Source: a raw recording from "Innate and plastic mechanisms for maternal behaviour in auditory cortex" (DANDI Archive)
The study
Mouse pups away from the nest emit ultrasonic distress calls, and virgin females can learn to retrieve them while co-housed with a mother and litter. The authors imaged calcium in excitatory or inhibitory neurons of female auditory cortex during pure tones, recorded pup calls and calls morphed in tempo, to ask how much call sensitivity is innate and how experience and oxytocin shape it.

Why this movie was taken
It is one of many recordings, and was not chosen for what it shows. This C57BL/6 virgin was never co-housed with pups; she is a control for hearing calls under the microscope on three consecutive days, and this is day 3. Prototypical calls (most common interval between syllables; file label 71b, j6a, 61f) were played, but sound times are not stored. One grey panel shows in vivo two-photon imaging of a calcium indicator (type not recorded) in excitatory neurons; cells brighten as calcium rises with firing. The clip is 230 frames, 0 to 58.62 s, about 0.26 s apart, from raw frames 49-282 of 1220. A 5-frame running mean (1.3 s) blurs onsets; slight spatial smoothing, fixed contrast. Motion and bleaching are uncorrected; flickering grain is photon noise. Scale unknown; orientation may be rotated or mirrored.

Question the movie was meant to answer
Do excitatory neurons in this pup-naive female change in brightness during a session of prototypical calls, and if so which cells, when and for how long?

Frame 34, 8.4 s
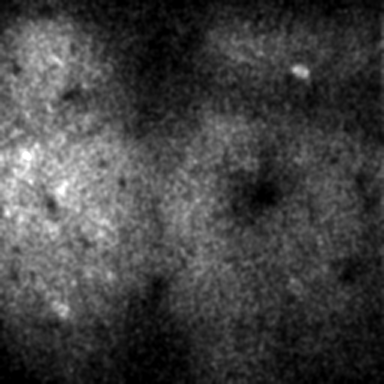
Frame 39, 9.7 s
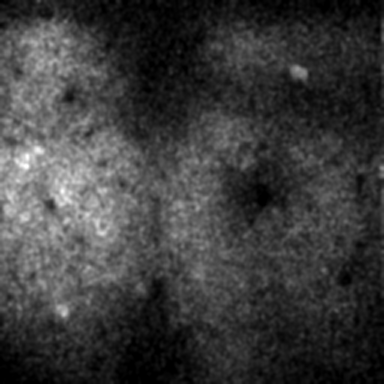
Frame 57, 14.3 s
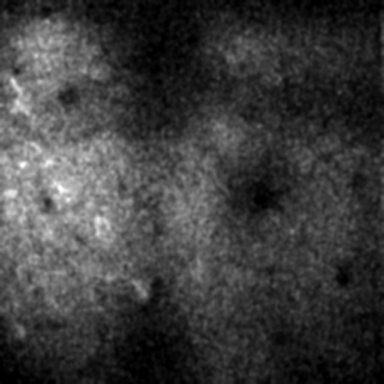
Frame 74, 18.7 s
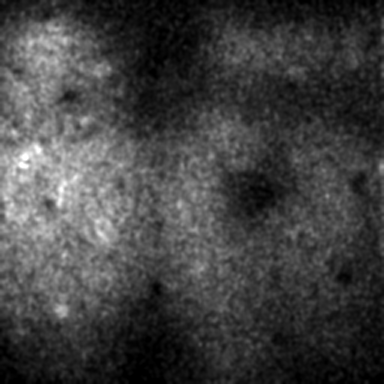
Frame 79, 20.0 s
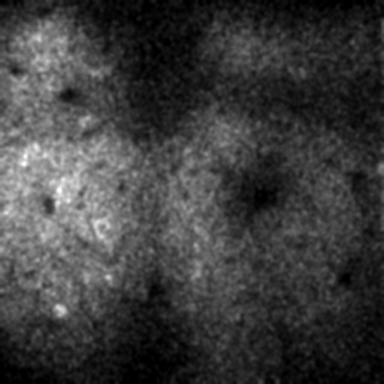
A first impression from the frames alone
A shared calcium response repeats almost exactly every 40 frames in a pup-naive female. Neuropil peaks at 8.7, 18.9, 29.2, 39.4 and 49.7 s, near frames 35, 75, 115, 155 and 195, with the same small set of bodies joining. The same bodies are already fading at 0 s, which fits a sixth event at about -1.5 s on the same beat. A spontaneous cortical rhythm would normally wander more, so an external clock, probably the calls, is likely. The spacing is a whole number of frames within the timing precision, so frame-triggered trials or concatenated trials should also be checked, because lost gaps between trials would distort the clip's time axis. The somata lag behind neuropil, which argues against a pure light or detector artefact.

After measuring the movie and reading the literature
Naive female's auditory cortex brightens every 40 frames
In one female mouse that has never lived with pups, four cell-like bodies and the surrounding auditory cortex brightened together at five of five moments spaced 40 camera frames (10.2 s) apart, most likely because pup calls were played on that schedule, although sound times are not stored.

The claim that matters, that calls cause the beat, cannot be tested directly here: sound times are not stored and no silent recording is offered.

What is seen is solid but narrow. In one pup-naive female, in one 59 s clip, auditory cortex brightens at five of five moments with a fitted period of 39.95 frames; none of 2000 surrogates was as regular. Four bodies (dimmer side, outer margin, lower edge, and the spot below the upper shadow) rise at all five, by 24 to 215%; 16 of the 20 rises exceed two robust standard deviations of the trace net of its surround. Because these bodies were chosen for joining in, I picked spots on two trials and tested them on the rest: they rose 0.28, and none of 31 control phases came near. Three of the four are also falling at the start of the clip, one weakly, as an earlier sixth event would give.

Several details fail. Only one of three points in the bright cluster exceeds its surround. The lag of cells behind neuropil is not general. The largest early brightening, near frame 22, is movement or focus change.

The best explanation is pup-call playback once per 40 frames, about 85%. Recording lengths of 30 x 40 + 20 and 50 x 40 + 20 frames suit such trials, though that split is my inference. A second mouse, NV39, co-housed rather than naive, rises at the same raw phase in six of six trials. That is moderate support: with five movies tried, one would land this close by chance about a third of the time. Its individual spots lock only weakly. The other four movies, all from pup-naive females, do not lock at this phase, and 731 locks at another along with movement. Nothing here speaks for naive females in general.

A light or gain change is not excluded for the diffuse part, because two broad dark areas rise 3.8% on the beat; out-of-focus neuropil would do the same. It cannot account for the bodies. Lateral shift is below one pixel at the last four events and fine structure is preserved, so movement is unlikely there; arousal is untested. The running mean cannot make the beat, but it blurs onsets and weakens the splice test.

The source paper could not be opened, but its abstract already describes naive sensitivity to prototypical calls. The nearest paper opened, PMC5830453, records pup-call responses in naive A1 under anaesthesia. What remains new is the recovered timing of one archive clip.

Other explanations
1. Spontaneous cortical rhythm, about 5%. For: the field and other bodies also brighten off the beat; 4 of 5 movies lack the phase. Against: regular over five events, 0 of 2000 surrogates as regular, whole-number period.
2. Laser, detector or light change on the trial clock: about 3% as sole cause, but NOT excluded for the diffuse part. For: the rise is about proportional to brightness (slopes 0.05-0.10, intercepts near 0). The darkest tenth rises 6.5 and 7.9% at two events, 1-2% at three. Two broad dark areas rise 3.8% each, against 5.6 and 3.3% in their surround, and 0 of 29 other phases match them; four small shadows rise 2-8%, below their rings (3-10%), not phase-specific (3, 10, 17 and 17 of 29 null phases match). So the reader's 'equal size in shadows' test is partly met, though out-of-focus neuropil would do the same. Against as sole cause: the four bodies rise 24-215%, and held-out spots lock.
3. Movement, focus change or startle on the trial clock, about 5%. Against: xy shift 0.2-0.8 px at the last four events, and fine structure matches before and during them (0.65-0.69 against 0.67-0.68). Event 1 has poorer match before it (0.51) and a 2 px shift. Sound-evoked arousal is untested.
4. Concatenated trials with lost gaps, about 5%. No sharp step at one phase, but the 5-frame mean weakens this test. It would change the seconds axis, not the responses.

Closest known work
Source paper PMC7677212: not openable; abstract read through the record. Same dataset; says naive virgins are sensitised to prototypical calls.
Nearest opened: PMC5830453 (passages): A1 recordings from naive mice and mothers during pup-call playback, recruitment larger in mothers. Same: call responses in naive A1. Differs: targeted patch under anaesthesia.
PMC13321355 (passages): states that mothers and experienced virgins, not naive virgins, show time-locked call activity in left A1. This clip sits awkwardly with that, but it is one animal on a third day of exposure, side unknown.
PMC11538960 (passages): two-photon calcium responses to vocalisations in young mice, 10 repeats per sound, neuropil subtracted. Differs in age, anaesthesia, adult male calls.
PMC8387235 (passages): call responses in virgin auditory cortex rise during co-housing (units, photometry).
Left as new: only the recovered 40-frame timing for this one clip, a help for reuse of the archive.

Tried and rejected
- First soma regions were misplaced by the caption strip on the sheets; re-read from difference maps, remeasured. A check soma numbers discarded.
- Small-tile locking after removing the field mean was not phase-specific, even in the main movie.
- Trial-to-trial map correlation peaks at phase 1 in main and 984 (0.126, 0.055), but with a second main peak near phase 8, so weak support.
- Averaging: a 5-frame mean of white noise reaches at most 0.45 when folded at 40 (95th percentile 0.27) against 0.59 seen, so the running mean did not make the beat. It widens events and blurs onsets. The clip is 234 of 1220 raw frames chosen by others, so persistence elsewhere is untested.
- Splice test: no clear step.
- NV39's shared phase was first treated as near proof; after the 0.32 calculation it is moderate support.

